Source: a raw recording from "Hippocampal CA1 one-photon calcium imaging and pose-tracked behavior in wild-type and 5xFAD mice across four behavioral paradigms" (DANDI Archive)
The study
A collection of 201 sessions from 47 mice, made for asking how CA1 cells represent place, movement, objects and context across days, genotypes and treatments. In the plain open field, mice explored a round 98 cm arena on three days; saline or MK-801 was given before day 2.

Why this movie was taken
One recording of many, not chosen for its content. Mouse F14, a 12-month-old 5xFAD (amyloid Alzheimer's model) male, moves freely on day 1, with no injection. Dorsal CA1 is filmed through a GRIN lens with a head-mounted miniscope; GCaMP6s brightens as calcium rises in active neurons. Left: fluorescence. Right: local dF/F above each pixel's 30th percentile, diffuse background removed, black 0 to white +70.6%; field-wide changes show only on the left. The clip lasts 59.43 s, starting 583 s into the session; each frame averages 10 camera frames (about 0.34 s), so fast events blur. Pixels 2.53 µm. Motion-corrected by the authors; lossy compression leaves blocky texture. Scored behaviour: mostly about 1-2 cm/s at 10-26 s, fastest (mean 16 cm/s) at 38-40 s; rearing 17.1-21.6, 24.9-26.2, 34.5-35.0 s; centre zone 37.7-38.3 s; by the wall 0-7.4, 45.6-46.7, 47.4-59.4 s.

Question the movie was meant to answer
Which CA1 cells change in fluorescence, when, and does this relate to the mouse's movement, rearing or position?

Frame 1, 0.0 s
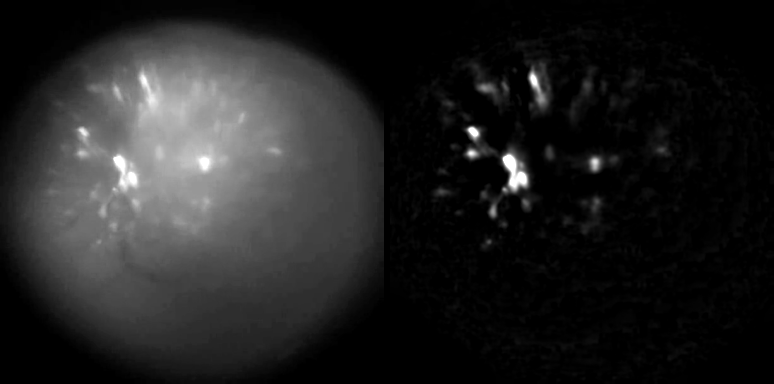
Dorsal CA1 pyramidal neurons combine input from CA3 and entorhinal cortex, and many fire as place cells, bursting when the animal crosses a particular location. Each burst opens voltage-gated calcium channels, and GCaMP6s reports the calcium with a decay lasting around a second or more, so fluorescence trails spiking. Local interneurons keep most pyramidal cells silent at any moment. In 12-month-old 5xFAD mice, other work finds heavy amyloid in CA1 (PMC11594373), and in APP/PS1 mice of similar age CA1 holds both hyperactive and hypoactive cells, in proportions that depend on behaviour (PMC9723144); plaques are unlabelled here. The recording asks whether individual cells' calcium follows place, running or rearing.

As the mouse stays by the wall, a small subset of cells already holds calcium above its own baseline. The strongest is a tight group of two or three probable somata beside dark, curved lines that are probably blood vessels, with weaker neighbours around it and one isolated cell farther into the field. Thin strands joining some bright spots may be dendrites, though lens distortion may stretch the elongated signals farther out. Much of the remaining field shows little local signal, from quiet cells, sparse expression or poor focus. One frame cannot tell rising calcium from decaying calcium, or place coding from persistently high activity.

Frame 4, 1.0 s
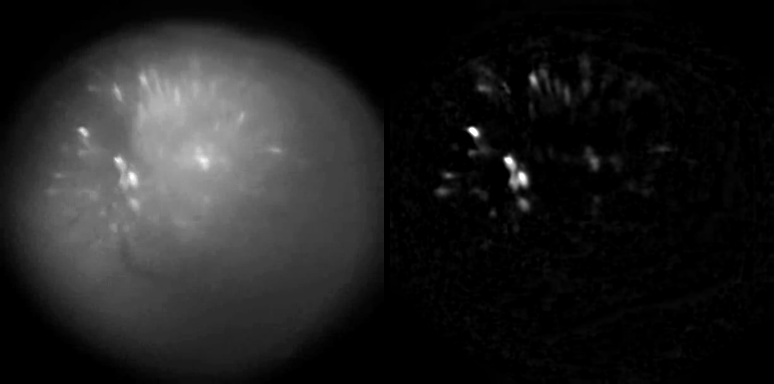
Most of the cells active at the start are now clearing calcium, so their bursts had probably ended at or just before the clip began. The isolated cell fades steadily over the second, as do the small cells beside the vessel and the strongest of the elongated cells. This gradual fall fits pumps and exchangers removing calcium while GCaMP6s slowly releases it. Such a shared decline might follow a brief synchronous population event, but its onset was not recorded.

Not all cells follow. The brightest cluster shrinks unevenly: its somata stay high while the bridge between them dims, separating them more clearly. The cell just below strengthens by 0.7 s and then holds, and a few cells toward the near edge of the field also rise. Opposite changes among neighbours argue against a simple focus shift and suggest that the active set is turning over. The mouse remains by the wall throughout, so wall contact alone cannot explain the turnover.

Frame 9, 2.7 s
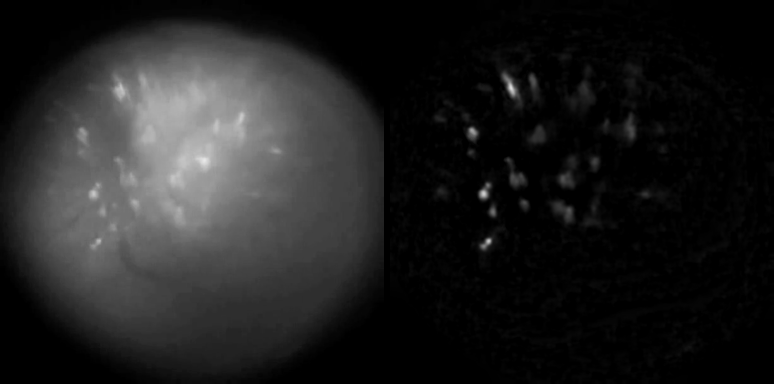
The active set has largely turned over, with new cells loading calcium one after another while the earlier ones clear theirs. The two main somata of the bright cluster by the vessels leave the top of the display range at about 1.3 s and then fall steadily, losing about a third of their remaining signal per frame, as expected for calcium clearance once bursting has stopped. The bright outer cell across the vessel starts to fall later, after 1.7 s, so it probably stopped bursting later; the isolated cell farther into the field had faded before either.

Recruitment is staggered. A small pair of spots at the lower edge of the active group begins rising at 1.3 s. By 2.0 s a second pair, an elongated cell and a hazy central patch have joined, and further patches follow by 2.4 and 2.7 s. The sharp spots are probably somata near focus, while the hazy patches may be deeper cells or neuropil. Several newcomers reach most of their brightness within one or two frames and then hold, as expected when a brief burst meets slow GCaMP6s.

This staggering does not look like one synchronous event. It could reflect successive place fields along the wall, but without the path or repeat visits that remains a guess.

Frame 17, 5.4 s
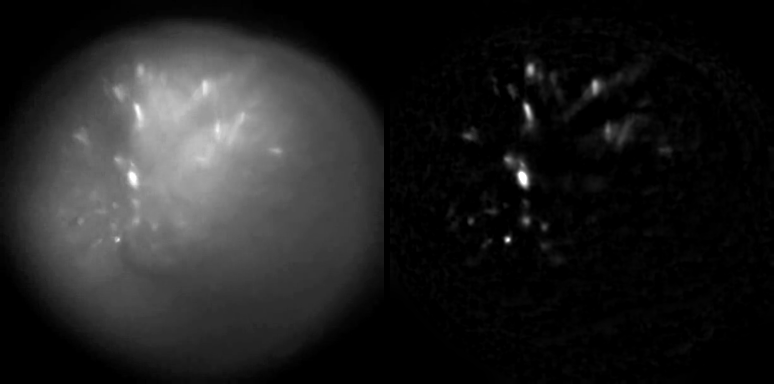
The CA1 population passes through a lull, then a different set of cells fires. From 2.7 to 4.0 s nearly all the earlier active cells fade together at varying rates, with little new recruitment, as expected when bursting stops and calcium is cleared.

At 4.4 s one cell beside the vessels jumps from near baseline to the brightest in the field within a frame, probably through a strong burst. It lies where a weaker pair glowed at 2.7 s, so it may be one of them firing again. It stays bright to 5.4 s, which could be continued spiking or just slow GCaMP6s decay. A compact spot below joins by 5.0 s and is already dimmer at 5.4 s, when three cells toward the upper part of the field light up.

Oblique streaks there may be dendrites or neuropil, although slight tissue movement beside a vessel could also produce them. The mouse is still by the wall, so wall contact alone explains neither lull nor recovery.

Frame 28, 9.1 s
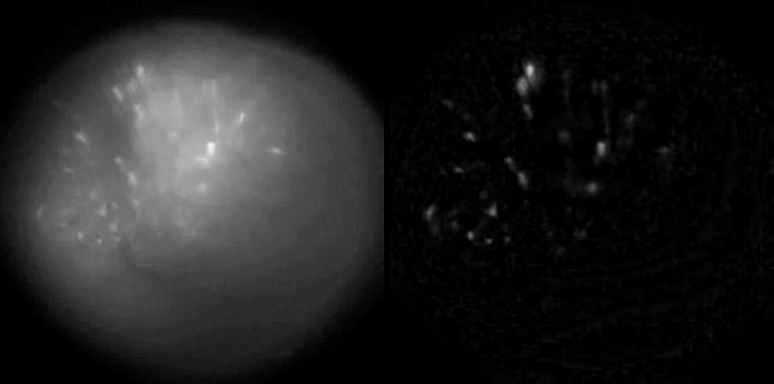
Individual CA1 cells fire strongly, then the active set changes as the mouse leaves the wall. By 6.0 s a central cell bursts and becomes the brightest in the field, with a streak running outward from it. It lies beside the isolated cell that was active at the start, not on it. The streak is probably a dendrite carrying calcium, although neuropil or lens aberration could contribute. It fades by 8.4 s while the soma still glows, as expected if a thin process, with more membrane per volume, clears calcium faster.

The pair beside the vessel shows renewed activity. As the cell that jumped at 4.4 s dims, its partner jumps by 5.7 s; both are fading at 7.1 s, then both brighten at 7.4-7.7 s. They may share input, but light spreading between them could exaggerate the coupling.

From 7.7 to 8.4 s the pair and the central cell drop sharply, while small cells across the vessel from the central cell light up one after another, continuing to 9.1 s. Wall contact ended at 7.4 s, so changing position or movement may drive this handover. One departure cannot establish that, and a slight focus shift could contribute.

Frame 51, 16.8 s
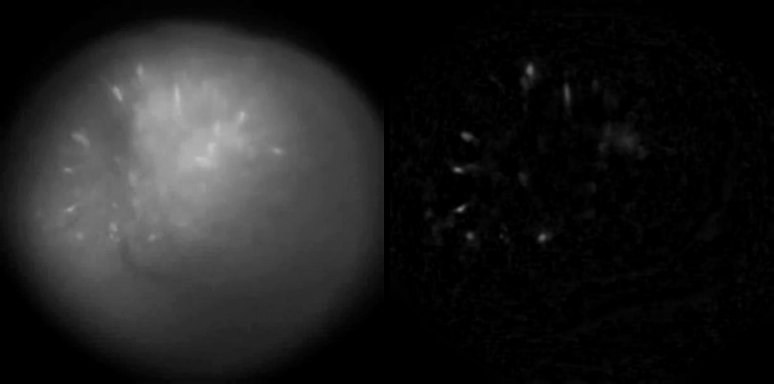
The mouse has slowed to about 1-2 cm/s since 10 s, yet CA1 cells keep firing in turn, so running is not required. By 10.4 s the pair beside the vessel and the central cell have dimmed, while a group of neighbours across the vessel brightens together, one trailing a thin streak that is probably a dendrite. A single cell by the vessel then dominates at 11.8 s but is weak at 12.8 s, when a different neighbour is brightest. An elongated cell appearing by 11.8 s stays visible to the end, through a population lull at 14.1 s, so it probably fires repeatedly.

Several cells recur: the streaked cell jumps again at 14.8 s, its streak returning with it, and is renewed at 15.8 s before fading; a spot below and a hazy patch, probably neuropil or deeper cells, glow alongside. Such returns could mean reactivated ensembles during slow movement, or place cells firing while the mouse lingers in their fields; slight focus shifts could mimic part of this. Rearing starts only at 17.1 s, so it did not trigger this recovery.

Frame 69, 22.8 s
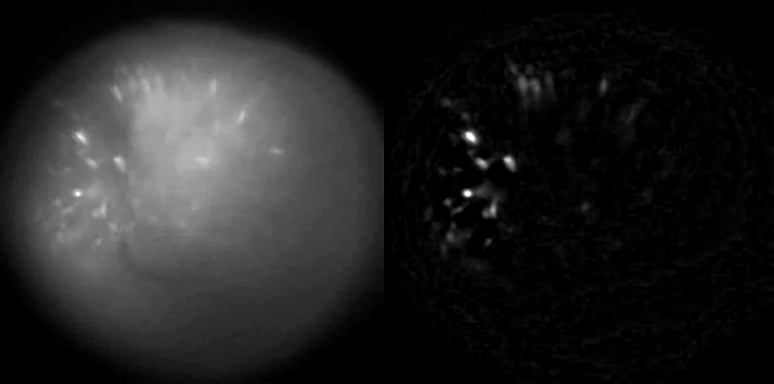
Across the rear (17.1-21.6 s), CA1 activity comes in surges separated by lulls, rather than as one sustained response. By 17.8 s a cluster across the vessel fires together with a cell beside the vessel, yet nearly all are dim at 18.8 s. The vessel-side cell then bursts hard from 19.5 s, dominating at 19.8 s and outlasting its neighbours through the lull at 20.8 s. The strongest surge comes at 21.8 s, just as the mouse lands: the vessel-side cell and the cluster jump together. A curved streak from one lower cell accompanies the first and this last surge, probably a dendrite loading calcium with its soma.

The active set then broadens: at 22.8 s new somata and hazy upper patches brighten while the vessel-side cell declines. Shared input could synchronise these cells, and 5xFAD hyperexcitability is possible but untested here. The cluster's falls are quick for GCaMP6s, with some cells halving in a single frame, so slight focus shifts during rearing may exaggerate them, although other steadily bright cells stay visible. Rearing alone does not explain the pattern.

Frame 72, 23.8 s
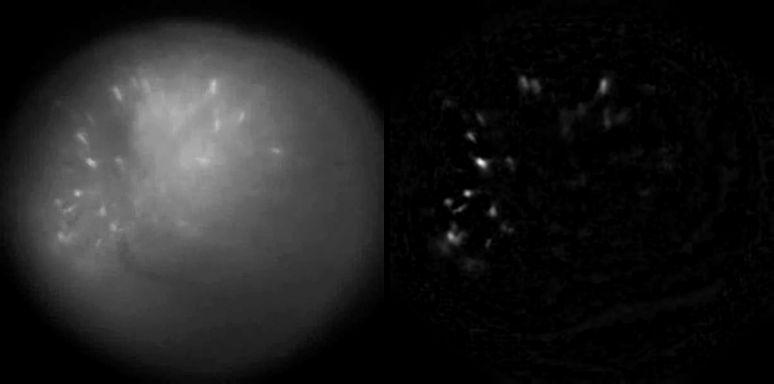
The CA1 population hands over from one set of cells to another and then quietens, all between rears while the mouse moves slowly. At 23.2 s the cell between the vessel-side cell and its bright upper neighbour jumps to become the brightest, probably after a strong burst, just as those two lose signal. A ragged patch at the lower edge of the group, a curved process and an elongated cell across the vessel gain at the same time, so neighbours are moving in opposite directions and a simple focus shift is unlikely.

A faint strand reaching from the bursting cell toward the vessel-side cell brightens with the former while the latter fades. It is therefore probably the bursting cell's own dendrite, though neuropil is possible, and it has almost gone by 23.8 s while the soma still glows.

After 23.2 s most cells decline together, consistent with calcium clearance after bursting stops; the elongated cell holds longer. With no rear in progress, this turnover needs no rearing trigger.

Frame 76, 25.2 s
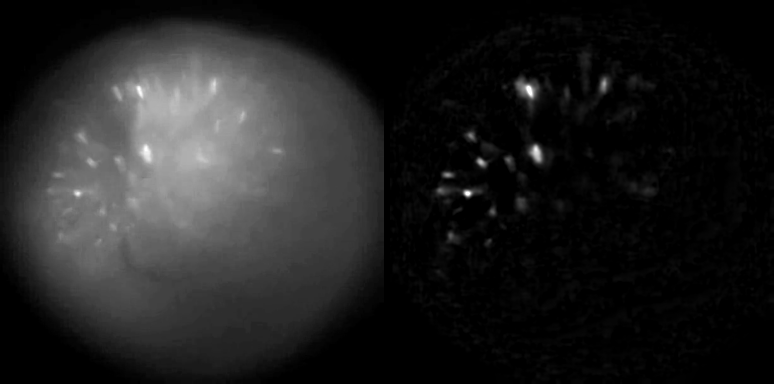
The lull ends as CA1 cells are recruited in two steps, the first before the mouse rears. Most cells are still clearing calcium at 24.2 s. By 24.5 s a compact soma and the uppermost bright cell of the cluster across the vessel have brightened together, probably each after a short burst. Because the scored rear starts at 24.9 s, it did not trigger this step, although preparatory movement or shared input could have.

The second step overlaps rear onset. A cell on the opposite side of the vessel is hazy at 24.8 s and among the brightest at 25.2 s, when one member of the upper pair also jumps while its partner changes much less. Meanwhile most of the cluster dims. Streaks flanking the compact soma strengthen as the soma itself dims slightly; they may be its dendrites or neighbouring neuropil. Similar streaks appear elsewhere, so a focus shift at the rear could contribute, but is unlikely to explain the strong, selective jumps.

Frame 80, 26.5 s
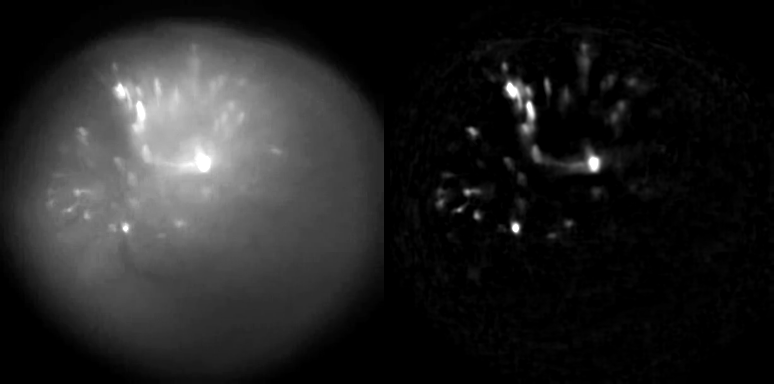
Strong bursts begin one after another in separate CA1 cells, from mid-rear through landing. At 25.5 s an elongated cell lights up between the upper pair and the cell that became bright across the vessel at 25.2 s, and it brightens further by 26.5 s. It is not the cell that burst at 23.2 s, which lies on the other side of the vessel and is fading. A compact soma farther along the vessel jumps from near baseline to very bright at 25.9 s and holds, while the cell bright at 25.2 s declines.

As the rear ends at 26.2 s, a central cell rises abruptly, becoming the brightest in the field at 26.5 s; it occupies the site of the isolated cell active at the start. A long strand reaching back toward the vessel and a short stub brighten with its soma, probably its dendrites loading calcium through back-propagating spikes. The strand's far end meets the fading cell, so contact between them cannot be inferred.

The upper pair blurs and dims at 26.2 s, and a third upper cell just outside it, silent until then in this sequence, surges to the top of the range by 26.5 s. Landing movement may shift focus, but these separate onsets favour cell-specific bursts. Whether rearing or landing drives them remains unclear.

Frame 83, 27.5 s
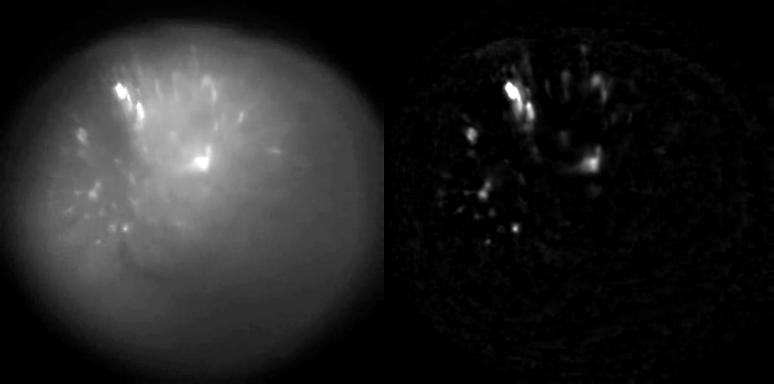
The post-landing bursts are mostly over, and CA1 cells now clear calcium at different rates while a few others join. The central cell falls clearly by 27.2 s, its long strand fading ahead of its soma. This supports a thin dendrite that sheds calcium quickly, though weakening light from the bright soma could contribute. The short stub now lies on the soma's other flank, so the earlier stub and this one may be different processes, or the later one a neighbour; a slight focus shift could also explain the change.

The compact soma along the vessel stays near its peak to 26.9 s and then dims steadily. The new upper cell stays at the top of the range, probably through continued or repeated spiking, and as the original upper pair fades it forms the upper member of a new pair with the elongated cell below it. Across the vessel, one cell brightens by 26.9 s and is fading by 27.5 s. Below it, a hazy patch gains as the adjoining spot loses signal. A hooked patch in the upper group appears at 27.2 s and holds. With no rear in progress, this turnover does not need ongoing rearing.

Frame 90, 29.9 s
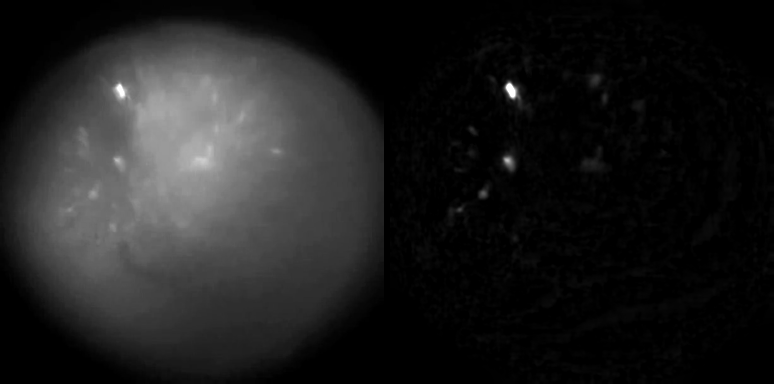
The CA1 population passes through another lull while one cell stays strongly active, and then another cell fires. From 27.5 to 28.9 s the central cell, the lower member of the upper pair and most cells across the vessel fade together, consistent with calcium clearance after their bursts ended. The central cell's long strand is gone by 28.9 s, but its short stub remains faintly visible beside the dim soma at 29.9 s, so it may be a thicker process or a neighbour.

The upper member of the pair stays bright more than three seconds after its surge, probably through repeated spiking, though display saturation could hide a slow decline. Its shrinking bright area hints at one. Hyperexcitability is possible but unproven.

Across the vessel, a paired spot dims, recovers at 29.2-29.5 s, then weakens as the vessel-side cell, already rising faintly, jumps at 29.9 s, probably in a new burst. No rear or wall contact is scored here, so neither is needed for this recruitment.

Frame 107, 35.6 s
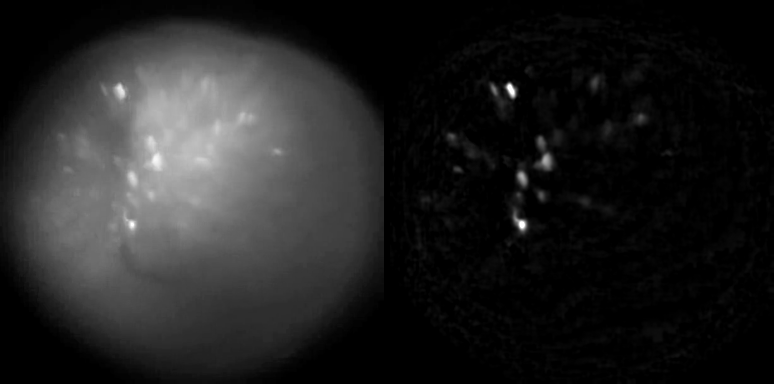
CA1 cells burst singly at first, and a broader group follows the next rear. The vessel-side cell has mostly cleared its calcium by 30.9 s, so its burst was brief. The upper member of the pair stays very bright, and the hazy tail beside it strengthens at 30.9 s, then recedes. This supports renewed calcium entry spreading into a dendrite, though scattered light or a defocused neighbour could also make the tail. Its raw fluorescence sits at the display ceiling until about 33 s, wavers, and is falling by 35.6 s. Nine seconds is long for GCaMP6s decay alone, so repeated spiking is more likely.

A cell across the vessel fires by 31.9 s and is faint by 32.9 s, when the cell just below the vessel-side cell surges. That cell has dimmed by 33.9 s but gains again at 35.6 s, while streaky upper signals shift, perhaps with focus.

During the 34.5-35.0 s rear only one cell clearly lights up, on the far side of the vessel at 34.9 s. After landing, several somata along the vessel are bright together at 35.6 s, including a strong one at the chain's lower end. Shared input around landing is possible, but similar recruitment has occurred without rearing.

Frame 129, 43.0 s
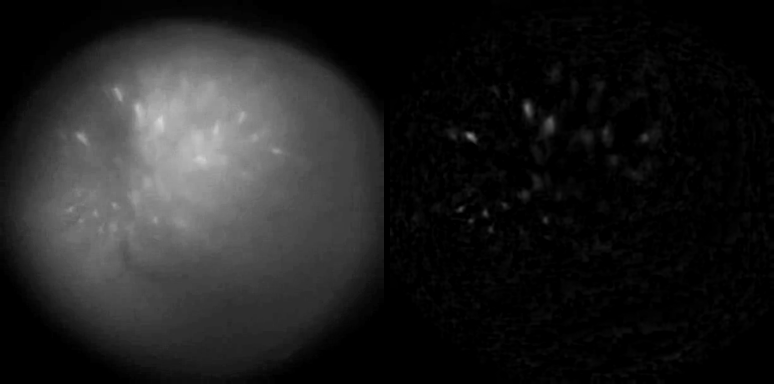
CA1 cells hand over repeatedly as the mouse crosses the centre and makes its fastest run, and population activity is weak a few seconds later. The chain along the vessel is still active at 36.9 s, with its lower end now resolving into two somata and a new cell firing beside them. The upper member of the pair, bright for about ten seconds, has dropped by 37.9 s, so its repeated spiking has probably stopped. That ending argues against a permanently hyperactive cell.

During the run, at 39.3 s, the chain's upper soma and the lower of the two end somata are bright again, while a long strand lights up across the vessel together with the soma that trailed a streak at 10.4 and 14.8 s. Its return with the same soma makes a dendrite likely. By 40.6 s the chain has dimmed and a soma near the shrinking strand dominates. Upper cells follow at 41.6 s, and most signals are weak by 43.0 s.

Sequential place fields could explain this, but similar turnover occurred during slow movement. Diffuse fluorescence across the tissue is also highest around this run, about 10% above its level during slow movement, which may be denser neuropil input with locomotion, although blood flow or tissue displacement could contribute.

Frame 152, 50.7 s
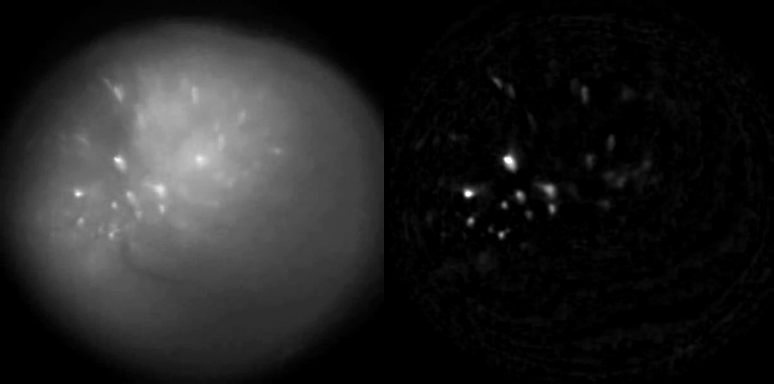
CA1 activity recovers from the weak phase and passes through successive groups of cells, ending in a strong burst among the lower neighbours. At 43.3 s, before wall contact (45.6 s), a cell set apart across the vessel, an upper cell at the vessel's edge and a lower cell surge in the same frame. The first stays visible through 48.0 s, probably through repeated spiking, but has nearly cleared by 49.4 s. The lower cell fades much sooner.

Most signals weaken and blur at 47.0 s. At 47.3 s, just as the mouse returns to the wall, the upper cell that had stayed bright earlier in the clip jumps from near baseline to the brightest in the field, and this time decays within about two seconds, so it can fire briefly and clear calcium. The cell set apart dips by about half at the same moment and recovers by 48.3 s, so a focus shift contributes to this lull. An elongated neighbour of the upper cell stands out at 49.4 s. Small lower somata join, and by 50.7 s a cell near the vessel and one at the group's outer edge are brightest as the upper cells decline.

This last group appears seconds into sustained wall contact, so place along the wall could drive it, though contact alone does not explain the delay. CA1 place cells are not arranged by field location (PMC12933062); a tilted focus could exaggerate the upper-to-lower shift.

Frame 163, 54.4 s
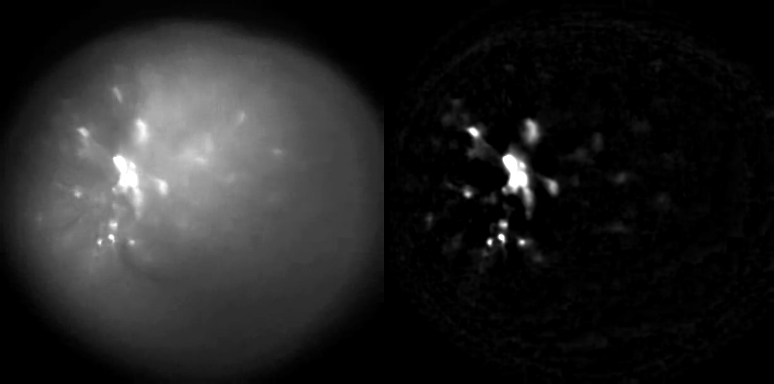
CA1 activity falls into another lull, then builds within about two seconds to one of the strongest clustered surges of the clip. Through 52.4 s most lower neighbours dim together, as expected when bursting stops and calcium is cleared. The outer-edge cell fires again first, by 53.1 s, with streaks on both flanks that are probably dendrites. By 53.7 s several somata beside the vessel and the small lower group brighten together, along with a curved process that is probably another dendrite.

At 54.4 s the vessel-side somata are so bright that they merge, through display saturation and scattered light, and upper neighbours join while the outer-edge cell fades. Their near-simultaneous rise suggests shared excitatory input or released inhibition. 5xFAD hyperexcitability is possible, but most of the field stays quiet, so this is not a field-wide discharge. A focus shift may contribute to the blurred shapes. Wall contact is continuous and no rear is scored, so neither alone explains the timing.

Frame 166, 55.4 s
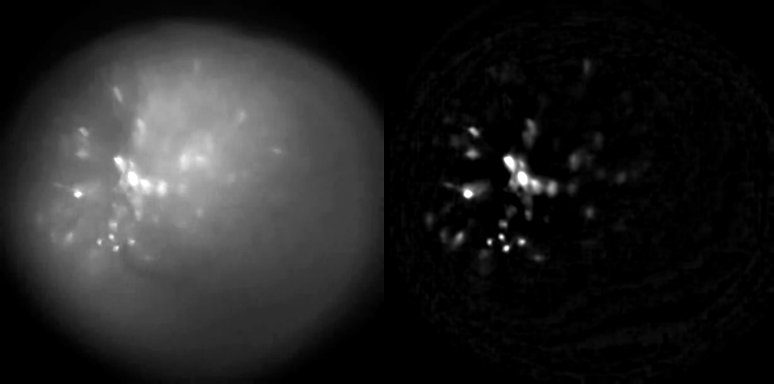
The clustered surge winds down by degrees as further CA1 cells fire one after another, so the shared drive probably passed quickly while recruitment continued. The merged vessel-side somata separate from 54.7 s, the upper one and a central one staying brightest. The curved process below them and the haze toward the upper neighbour fade faster, as expected if thin dendrites clear calcium before somata.

Just beside this cluster, a soma rises from 54.7 to 55.1 s, and by 55.4 s the cell next to it is brighter too. An elongated cell near the group's outer edge peaks at about 55.1 s, when a new soma joins the small lower group.

At 55.4 s the outer-edge cell jumps again after about a second of low signal, probably in a second burst. Its flanking streaks return with it, strengthening the case for dendrites, though scattered light could contribute. These staggered, cell-specific onsets during continuous wall contact are not explained by a focus shift or wall contact alone.

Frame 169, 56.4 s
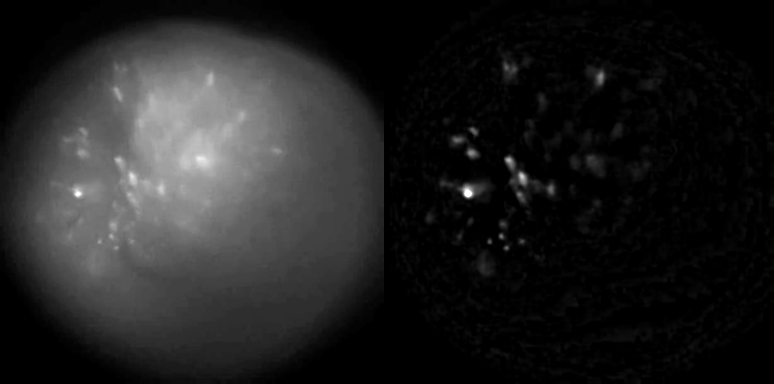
Most CA1 cells in the surge are now clearing calcium, while one cell stays strongly active and a few others are recruited. The vessel-side somata, the row beside them and the small lower group fade together through 56.4 s. The elongated cell near the outer edge fades faster, so its burst was probably brief. The outer-edge cell stays at its peak with its flanking streaks, although a second at this level could be continued spiking, slow GCaMP6s decay or display saturation.

By 55.7 s an upper elongated cell with a faint tail, probably a dendrite, and a hazy upper patch have brightened. Both hold, then dim slightly. A spot beside the upper outer pair also gains.

Meanwhile, the raw fluorescence shows diffuse glow strengthening across the upper central tissue, where local signals are weak. This may be neuropil input or deeper cells, though a focus shift could contribute, and removing this background may exaggerate some local fading. Wall contact continues without rearing, so neither explains this turnover alone.

